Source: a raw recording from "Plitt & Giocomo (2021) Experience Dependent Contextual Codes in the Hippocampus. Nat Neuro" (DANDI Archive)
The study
The authors image hippocampal CA1 in head-fixed mice running virtual tracks whose appearance blends between two extremes (morph 0 and 1), and ask how prior experience shapes the coding of position and context. Rare morph mice trained largely on the extremes; frequent morph mice saw all morphs equally often.

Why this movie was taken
It is one of many recordings made to compare these groups, and was not chosen for what it shows. Awake female rare morph mouse R4 (CaMKII-cre), two-photon imaging of the CA1 pyramidal layer. Excitatory neurons express GCaMP6f from an AAV (brighter when calcium rises). Left: fluorescence. Right: same field, rise above each pixel's clip median divided by local noise, so steady signal is hidden and faint speckle is noise. Clip 0-44.95 s, 140 frames about 0.32 s apart, each averaging 5 raw frames, aligned and smoothed over neighbours, so fast events are blurred; small motion may remain. No scale. Laps: 23 (morph 1) to 0.8 s; 24 (morph 1) 2.8-21.7 s; 25 (morph 0) 23.7-41.5 s; 26 (morph 0) from 43.5 s. Rewards: 12.8 s (291 cm), 33.4 s (275 cm). Licking: 10.5-14.2, 15.2-15.4, 29.4-35.6 s.

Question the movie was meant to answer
Which CA1 cells are active, and when, relative to track position, morph, running and reward?

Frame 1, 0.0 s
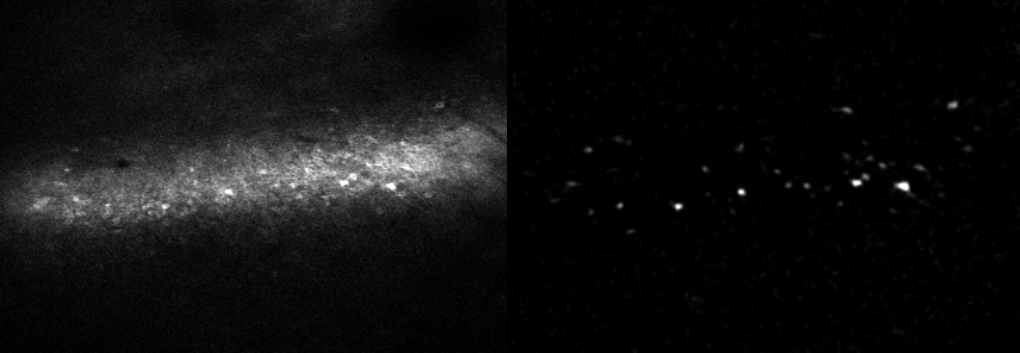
The tissue is hippocampal CA1, where the optical plane cuts the curved pyramidal layer as a band of packed, GCaMP6f-expressing excitatory cell bodies, flanked by darker layers that hold mostly their dendrites and axons. Pyramidal cells combine input from CA3 and entorhinal cortex. When one fires a burst, voltage-gated channels admit calcium, and GCaMP6f brightens, then fades over roughly a second or less, so each flash marks recent spiking rather than single spikes. In other work, many of these cells are place cells, firing in one stretch of track and often changing their firing, or "remapping", when the context changes. Here, one full lap and a fragment of another at each extreme morph let us ask which cells return at the same place and which depend on context.

Now, as the mouse runs the last stretch of lap 23 (morph 1, near 450 cm), activity is sparse: about half a dozen cells stand well above their own baseline, with dimmer ones scattered among them, while most of the labelled layer stays near baseline. The strongest cell also shows a faint, thin process slanting away from its body, probably a dendrite sharing the calcium rise. Two active spots lie outside the dense band, perhaps displaced pyramidal cells or dendrite segments. These cells could code the track end, but one frame cannot separate position from chance bursting.

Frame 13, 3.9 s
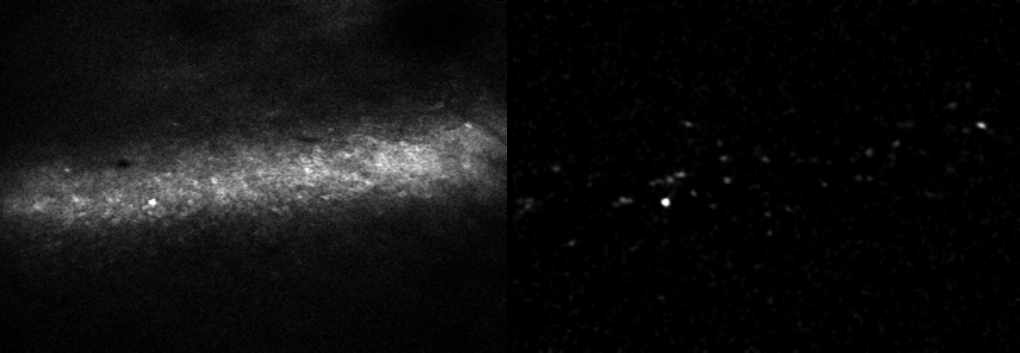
CA1 hands activity from one small set of cells to another as lap 23 gives way to lap 24. The late-lap group, including the cell with the slanting process, is strongest up to about 0.6 s, then fades through the gap between laps, as expected once firing stops and calcium is cleared. A cell just outside the dense layer behaves differently: it climbs as the lap ends, peaks at 1.3-1.9 s and is nearly gone by 3.9 s. So long a signal suggests repeated bursts, and its compact shape favours a displaced cell body over a dendrite segment. It is not alone: within the layer, other cells flash in turn between 1.3 and 2.9 s, and a small spot deep outside the band peaks at 2.6 s, so the gap has its own short sequence.

Early in lap 24, most of these cells are quiet. A cell toward the other end of the layer appears by 3.2 s and dominates at 3.9 s. The turnover fits position coding, with the gap cells perhaps responding to the lap transition. No licking or reward occurs here, and the mouse keeps running at roughly 30-40 cm/s, so stopping cannot explain the gap activity. Lap 25's start will test whether the new cell depends on context.

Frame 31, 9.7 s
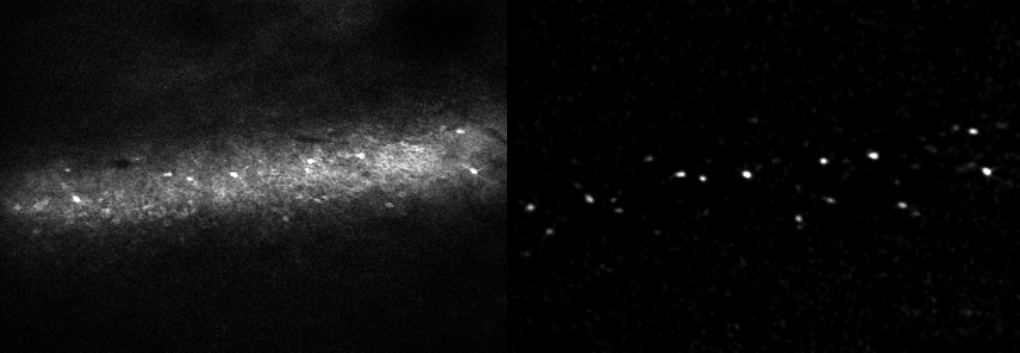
CA1 runs through two fuller waves of activity in lap 24, separated by a quieter stretch. Around 4.9 s many scattered cells join the earlier dominant cell, which fades over the next second. By 5.8 s membership has shifted: the strongest newcomer dims while others climb, and one near the far end of the layer outlasts them to 6.8 s. This staggered turnover resembles overlapping place fields more than one synchronous population burst.

From 6.8 to 8.7 s fewer cells are strong, and then about a dozen are bright at 9.7 s. Several of these were already dim at 8.7 s, so the second wave builds partly by ramping. Its cells are spread along the layer, matching work in which neighbouring CA1 place cells share no more tuning than distant ones (PMC12933062). One cell from the first wave returns in the same spot at 9.1-10.0 s, as a cell with two fields would.

The second wave precedes licking and reward, so consumption cannot explain it. Faster running does not either: the mouse ran fastest, about 51 cm/s, between 6 and 8 s, when activity was already thinning, and about 26 cm/s as the second wave built. Position and approach remain.

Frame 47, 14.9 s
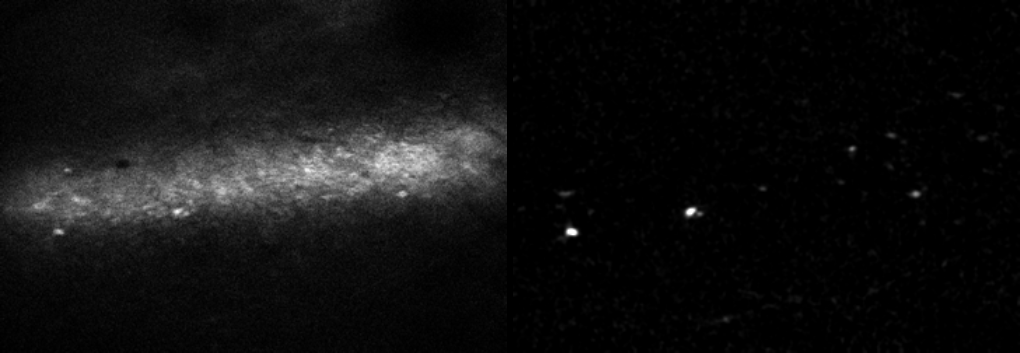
CA1's second wave carries on through the approach to reward, then collapses around its delivery. From 9.7 to 12.3 s its membership keeps shifting: several early cells dim, a mid-layer cell climbs to lead at 11.3-12.3 s, and one near the far end stays strong throughout. Licking starts at 10.5 s without ending the wave, so licking alone does not silence these cells. By 13.3 s, just after reward at 12.8 s, most have faded, and at 13.9 s only weak signals remain. The mouse has nearly stopped to drink: it averages about 6 cm/s from 12 to 14 s and moves only some 16 cm, so loss of running-related drive is a better account than many fields being left at once, though drinking itself could contribute.

During a pause in licking, with the mouse still slow, two sites along one edge of the layer become strong by 14.6 s and dominate at 14.9 s, joined by a weaker one already visible at 13.9 s. They may be a post-reward or restart group. The layer's texture changes slightly over the same second, but without a large focus shift, so firing is the likelier cause.

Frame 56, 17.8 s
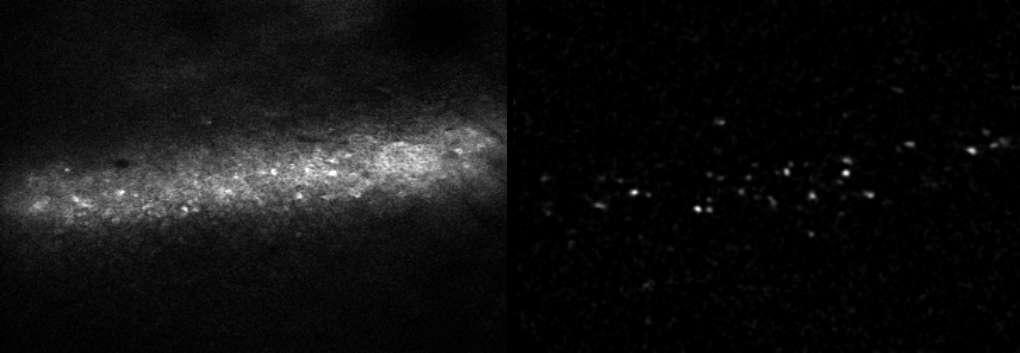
CA1 restarts after the reward lull, and activity passes from two strong sites to a broad, changing group of cells. By 15.5 s several mid-layer cells have joined, and by 16.2 s others lead. The early site outside the dense band stays bright to 16.5 s, then fades by 17.5 s. In the other early site, the brightest spot dims while immediate neighbours take over by 16.2 s. Such close neighbours peaking in turn favours real firing over the focus shift raised earlier.

Licking ends at 15.4 s without interrupting the build-up. The mouse does resume running, from about 9 cm/s at 14-16 s to 36 cm/s at 16-18 s, covering some 60 cm of track, which would carry these cells through successive place fields; renewed movement or a post-reward signal could also contribute. By 17.5-17.8 s activity is weaker per cell, spread over about as many cells along the layer as before, with few still strong. Fading calcium from earlier cells probably overlaps newly recruited ones.

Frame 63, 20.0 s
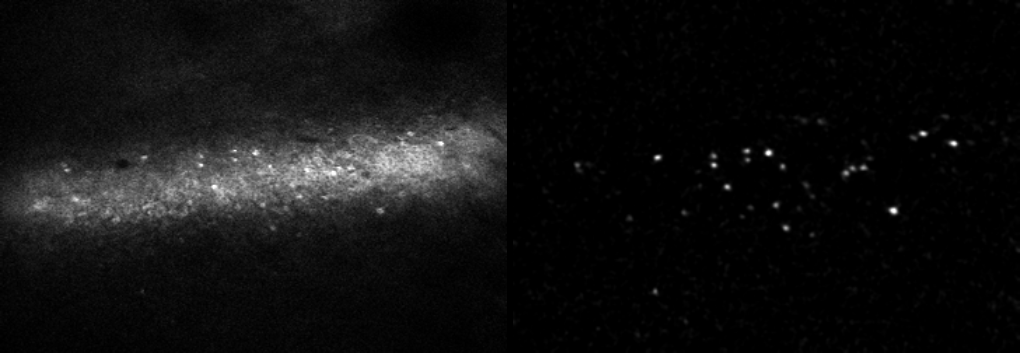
CA1 nearly replaces its active group as the mouse covers the last part of lap 24. Most of the cells sharing activity at 17.8 s dim by 18.8 s, supporting the idea that much of that broad signal was fading calcium. One mid-layer cell strengthens first, at 18.1 s, and a cell at the layer's edge follows at 18.4-18.8 s. Both weaken markedly by 19.4 s, as a new group appears, many of its cells near the borders of the layer. That group also turns over: an upper-edge cell and two lower-edge neighbours lead at 19.4 s and dim by 20.0 s, while several upper-edge cells build and a different lower-edge cell, further along, becomes one of the strongest.

Staggered peaks of about a second suit successive place fields better than one shared burst. Neither licking nor reward accompanies them, though running speed could still contribute. Two close pairs of spots brighten together; each could be neighbouring cells, or one cell's cytoplasm around its GCaMP-poor nucleus.

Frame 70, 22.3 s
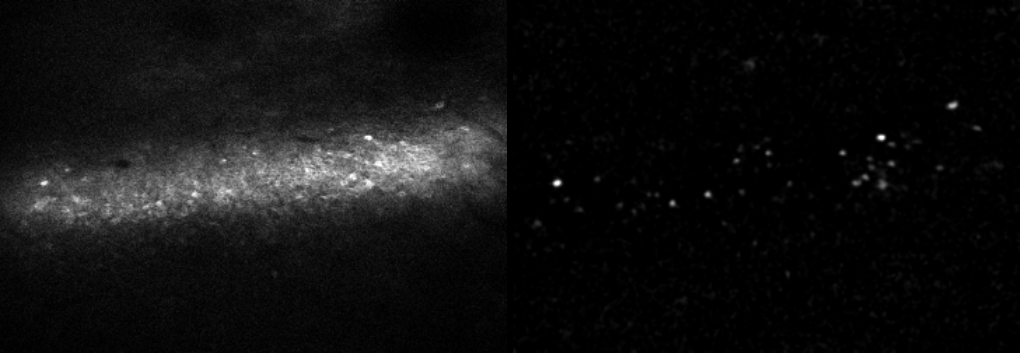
CA1 passes activity from the late-lap group to a smaller set as lap 24 ends. Most cells active at 20.0 s decline by 21.3 s, while one on the layer's lower edge peaks near 21.0 s, is still strong at 21.3 s and is nearly gone by 22.0 s. Three cells spread along the layer join the lead by 21.3 s. Two weaken soon after, but the third, first visible at 20.7 s, is still bright at 22.3 s, more than half a second into the gap between laps, probably from repeated bursts plus slow calcium clearance. The cell with the slanting process that led late lap 23 stays quiet, although both laps are morph 1.

In the gap, a cell near one end of the layer brightens sharply between 22.0 and 22.3 s. The displaced site that fired in the gap after lap 23 also returns: it emerges at 21.7 s and climbs by 22.3 s in the same spot, at a lower level. Its return supports a track-end or transition response. In a similar task, some CA1 cells keep their place in a sequence even between laps (PMC12229899). No licking or reward explains this handover, and the mouse is running fast, about 40-50 cm/s; the changing scene could contribute.

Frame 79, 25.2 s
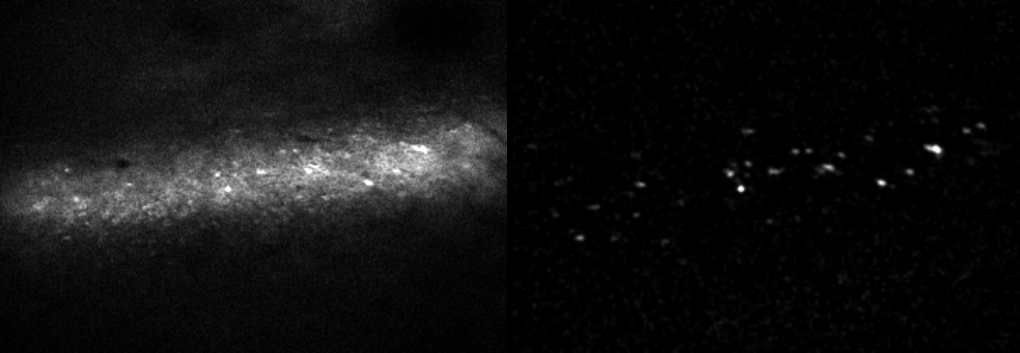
CA1 carries one strongly active cell from the gap into lap 25 (morph 0) while a changing cast forms around it. This cell, faint at 22.3 s, rises steeply to 23.3 s, before the lap begins at 23.7 s, so the start of lap 25 cannot have triggered it. It stays bright to 24.3 s and then declines, which suggests repeated bursts. Thin processes beside its body at 23.3 s are probably dendrites sharing the calcium rise.

The displaced gap site is gone by 23.3 s. A spot beyond the opposite edge and a mid-layer cell both peak near 23.0 s, and both had fired at 2.6 s in the previous gap, at the same point just before a lap. The gap sequence therefore partly repeats, which favours a response to the transition over chance.

A small cluster near one end of the layer is active around 23.9 s and fades by 25.2 s, when new mid-layer cells and an elongated site, perhaps touching neighbours, have risen. This handover fits early-track place fields, with no licking or reward. From about a second into the lap, the active set shows no resemblance to that at the same stage of lap 24: the cell that opened lap 24 stays dark. That is what remapping would produce, but this single pair of laps cannot yet separate it from lap-to-lap variability.

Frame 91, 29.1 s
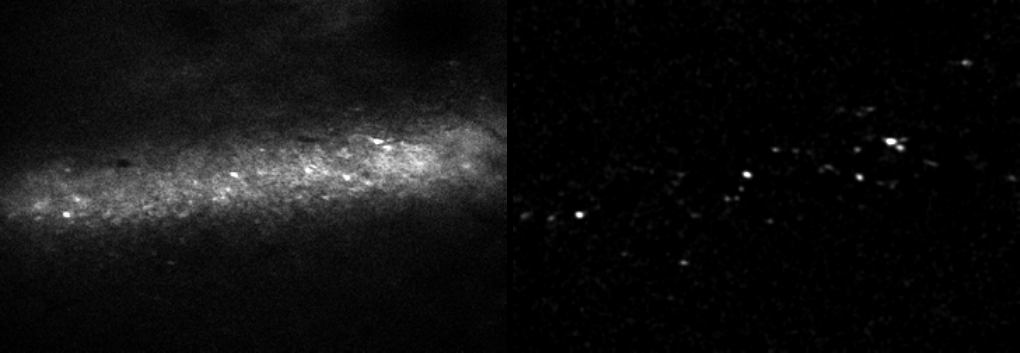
CA1 moves from a broad early-lap group, through a brief lull, to a few strong cells as the mouse advances through lap 25 (morph 0). The elongated site leading at 25.2 s fades by 26.5 s, while weaker activity spreads along the layer. At 26.8 s a lower-edge cell and one near the far end flash together, and by 27.2 s most cells are dim. A mid-layer cell and one on the lower edge dip then rebound together by 27.8 s. The resting texture of the layer is unchanged at that moment, so focus motion is unlikely; a momentary loss of shared drive, or separate bursts, could produce it.

From 27.8 s widely separated cells rise sharply. One near the opposite end stays strong to 29.1 s; elsewhere, a leading cell dims as its immediate neighbour overtakes it, as staggered place fields would produce.

This build-up precedes licking at 29.4 s, as lap 24's second wave did, so approach or anticipation may contribute in both contexts. The cast is mostly new. Two cells from lap 24's first wave fire again at 28.5 s, but more than a metre further along the track, and one from its second wave is active here over a broader stretch that includes its lap 24 position.

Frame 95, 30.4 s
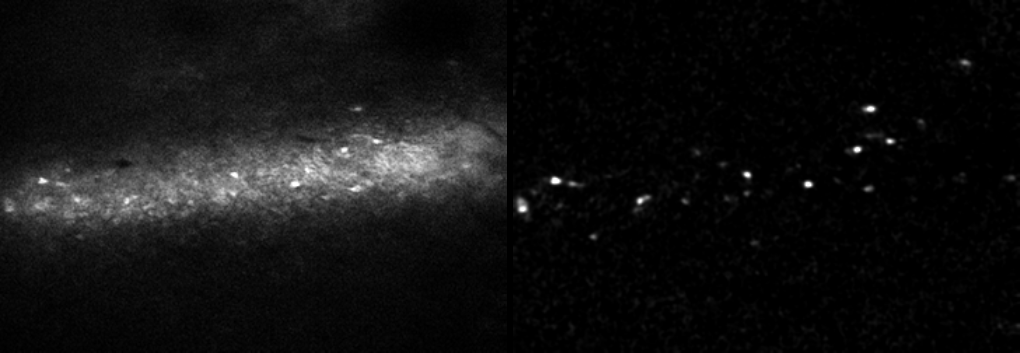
CA1 recruits a new group of cells as the mouse starts licking on its way to the lap 25 reward, while the previous group fades selectively. The cell that was strong near one end of the layer falls steeply by 29.8 s and is gone by 30.4 s. Around it, several sites, faint at 29.4 s, climb together. Two neighbours there then diverge: the elongated one leads at first, then weakens as the compact one overtakes it. A mid-layer cell persists throughout, so one common change in drive or focus is unlikely to explain the turnover.

Toward the opposite end, the former leader dims as a site just outside the dense band strengthens, and another mid-layer cell appears at 30.1 s.

As in lap 24, licking does not silence the layer, and reward is still three seconds away. Some newcomers begin rising with lick onset, so position, reward anticipation and licking itself all remain possible drivers.

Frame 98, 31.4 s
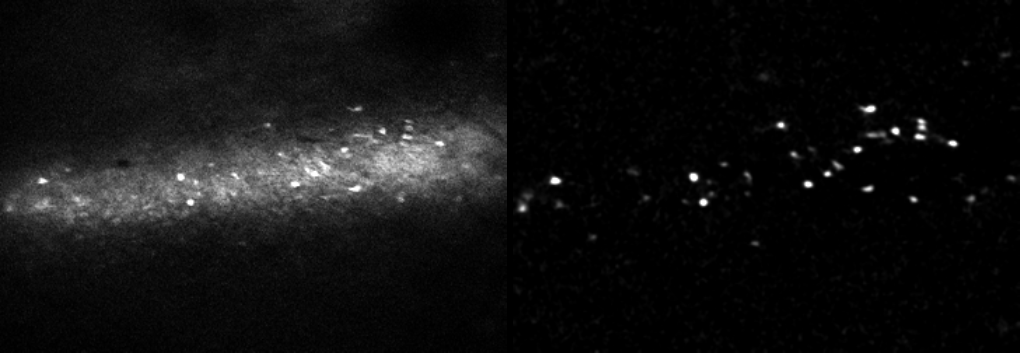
CA1 recruits a second, larger set of cells on top of its persisting lap 25 group as the mouse, still licking, nears reward. The number of active sites nearly doubles between 30.4 and 31.4 s, making this the largest active group so far. Two neighbouring mid-layer cells rise steeply from 30.7 to 31.0 s. A dense cluster near one border of the layer fills in over the same second: one site strengthens first, and those stacked beside it follow by 31.4 s. That stagger suggests separate, tightly packed cells rather than one cell's cytoplasm or dendrite.

The turnover is selective. One cell in this cluster fades as its close neighbour climbs to replace it, and cells elsewhere in the layer also dim, while several hold steady. This fits overlapping place fields better than a uniform focus shift. The site outside the dense band stays bright and shows a short process, favouring a displaced cell body with a dendrite.

Many newcomers rise more than a second after lick onset, so the first lick is an unlikely direct trigger. The mouse is slowing, to about 16 cm/s, so faster running cannot explain the recruitment either. Reward is still two seconds away, leaving position, anticipation and sustained licking as candidate drivers.

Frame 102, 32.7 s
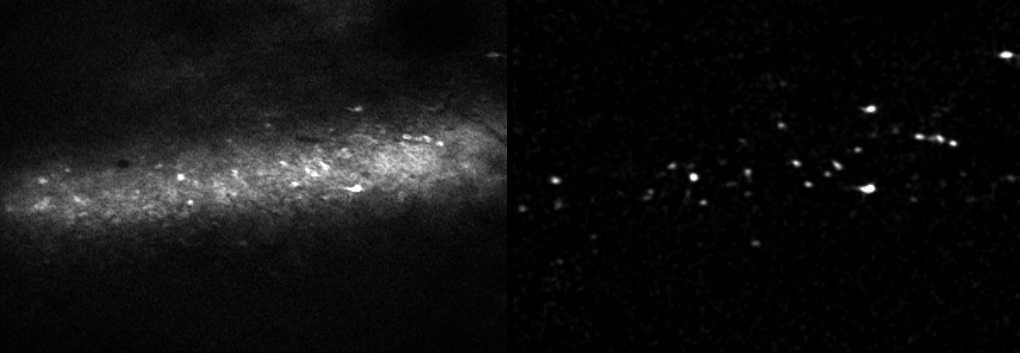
CA1 thins its pre-reward group while two widely separated sites ramp up. Most of the cells active at 31.4 s, including those near one end of the layer and several mid-layer ones, dim by 32.7 s, probably as their firing stops and calcium clears. Against that trend, a cell on the lower edge dips at 31.7 s, then climbs to become one of the strongest, with a short process now visible, probably a dendrite. It is the same cell that flashed at 26.8 s, over a metre earlier on the track. A site well outside the dense band rises for over a second; its elongated shape leaves either a displaced cell or a dendrite segment possible.

In the stacked cluster, the upper two sites fade while the lowest persists and a site beside it strengthens, supporting separate cells.

Licking continues and reward is still 0.7 s away, so delivery cannot have started this decline. The mouse is slowing, from about 16 cm/s at 30-32 s to 5 cm/s at 32-34 s, which could contribute, but the simultaneous ramps argue against a uniform loss of drive and fit a handover between place fields or reward-approach cells.

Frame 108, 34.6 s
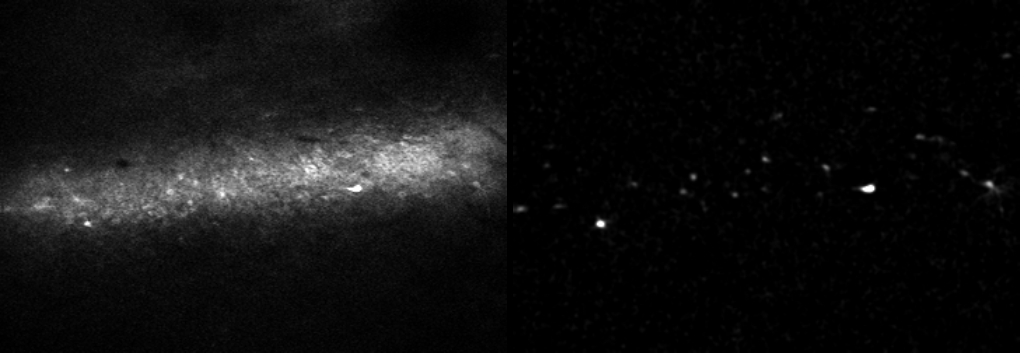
CA1 settles into a sparse post-reward state in lap 25, as it did in lap 24, but one cell keeps firing through it. The row of sites along the layer's upper edge has largely faded by 33.3 s, just before reward at 33.4 s, so that decline began without it. The far site outside the band holds until 33.6 s, then dims over about a second, as expected when firing stops and calcium clears.

The lower-edge cell stays bright throughout, too long for one burst, so it probably fires repeatedly. In other work some CA1 cells fire at a fixed position relative to reward (PMC12229899). A plain reward or drinking response fits poorly here: this cell began before reward, flashed at 26.8 s well short of it, and stayed silent through reward and licking in lap 24 (morph 1). A place cell tied to this context, whose field the nearly stationary mouse has not left, is at least as likely.

New activity is limited. A site above the layer rises around 33.3 s and fades after 34.0 s. At 34.6 s a lower-edge cell toward the opposite end brightens sharply from a faint start, and a star-shaped site with radiating processes appears, probably a cell body with dendrites in plane. The mouse moves at only 5-9 cm/s while licking continues, so drinking, slowing and position remain confounded for the lull.

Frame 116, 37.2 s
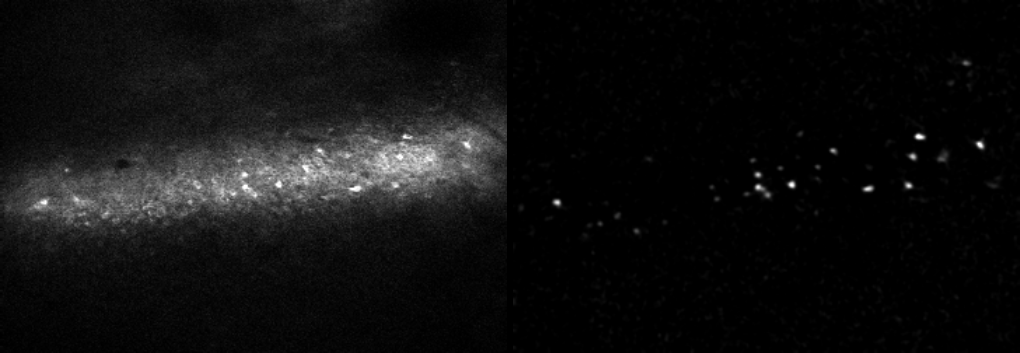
CA1 leaves its post-reward lull and rebuilds a broad active group as licking ends in lap 25. Until 35.6 s only a few cells dominate. The star-shaped cell peaks at 34.9-35.3 s; its processes are gone by 35.6 s while its body stays bright, as expected if thin dendrites clear calcium faster than the soma. The cell at the opposite lower edge holds to 35.6 s, then fades.

From 35.9 s, just after the last lick, new cells climb along the layer. A site above the band peaks near 36.2 s and is nearly gone by 36.9 s, when a tight mid-layer cluster and a cell at the near end have appeared. One upper-edge cell was already ramping during licking, so the lick offset did not trigger every member. It had also fired in the row before reward, fell silent around delivery and now returns in the same spot.

The long-active lower-edge cell finally dims after 36.2 s, as the mouse moves off, fitting a field at this place or relative to reward. Recovery about 2.5 s after reward resembles lap 24, and running does resume, from about 9 to 26 cm/s, as it did there.

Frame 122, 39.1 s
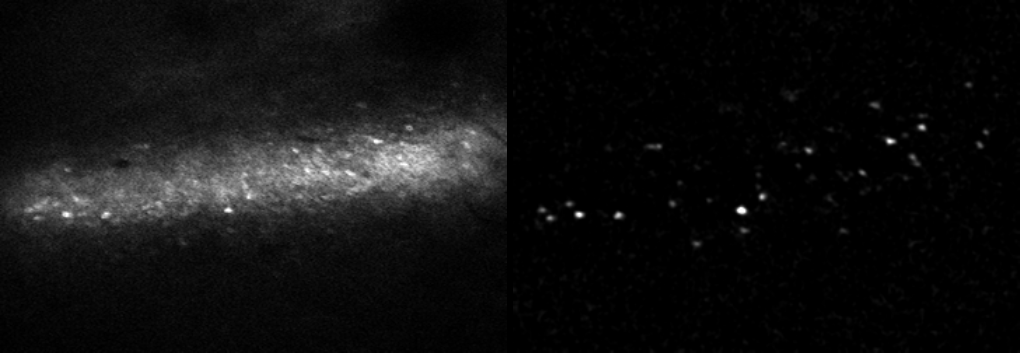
CA1 hands activity through a staggered sequence as the mouse covers the later part of lap 25 (morph 0). The mid-layer cluster narrows to two stacked sites that stay bright through 38.2 s, then fade by 38.8 s. Close by, a lower-edge cell is just detectable at 38.2 s and ramps to become the strongest at 39.1 s. Toward the near end, another lower-edge cell rises from 37.5 s and holds to 38.2 s, then dims as its neighbour along that edge strengthens. An upper-edge cell fades as another nearby takes over, peaking at 38.2-38.5 s.

Two of these newcomers, the near-end neighbour and the upper-edge successor, had led together at 28.1-29.4 s, before licking. They now fire again more than a metre further on, so at least some cells have two active zones in this lap, perhaps because the scenes or speeds resemble each other.

The opposite changes among neighbours argue against a uniform focus shift and fit successive place fields, as in late lap 24. Licking and reward cannot directly drive them, though running speed could contribute.

A faint thin process far below the band appears from 37.8 to 38.8 s, probably a dendrite or axon of a cell not traceable here.

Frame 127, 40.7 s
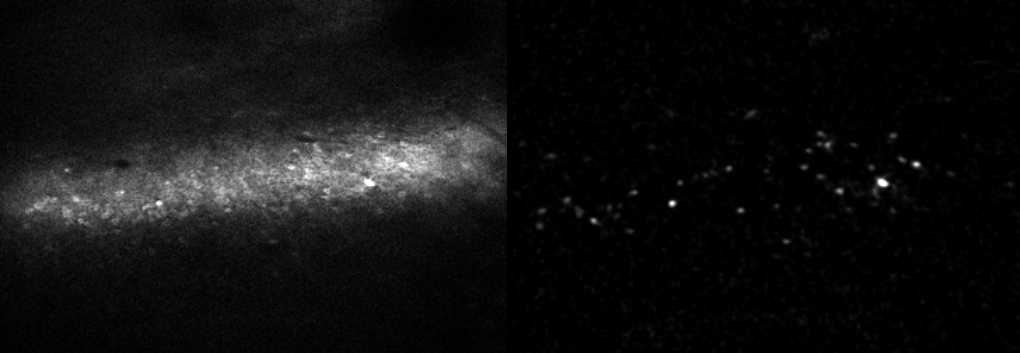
CA1 moves on to another group of cells as the mouse nears the end of lap 25 (morph 0). The lower-edge cell that led at 39.1 s holds through 40.1 s, then falls steeply by 40.7 s, probably as its firing stops and calcium clears. Toward the near end, two close sites climb by 39.5-39.8 s; the upper is almost gone by 40.7 s while the lower persists, so they are probably separate cells. The lower one also fired at 21.3 s, late in lap 24, so it is active in the last part of the track in both morphs.

Toward the far end, one cell brightens from 39.5 s and peaks around 39.8-40.1 s with a thin slanting process, probably a dendrite. It resembles the late lap 23 leader but sits a few cell widths away, so it is a different cell. Another nearby, faint at 40.1 s, leads by 40.4 s, with diffuse signal beside it, perhaps dendrites. This is the cell that bridged the gap into lap 25, and it now starts before the lap has ended.

These staggered peaks fit successive late-track place fields. Licking and reward are absent, so only position, running speed or the approaching track end remain obvious drivers.

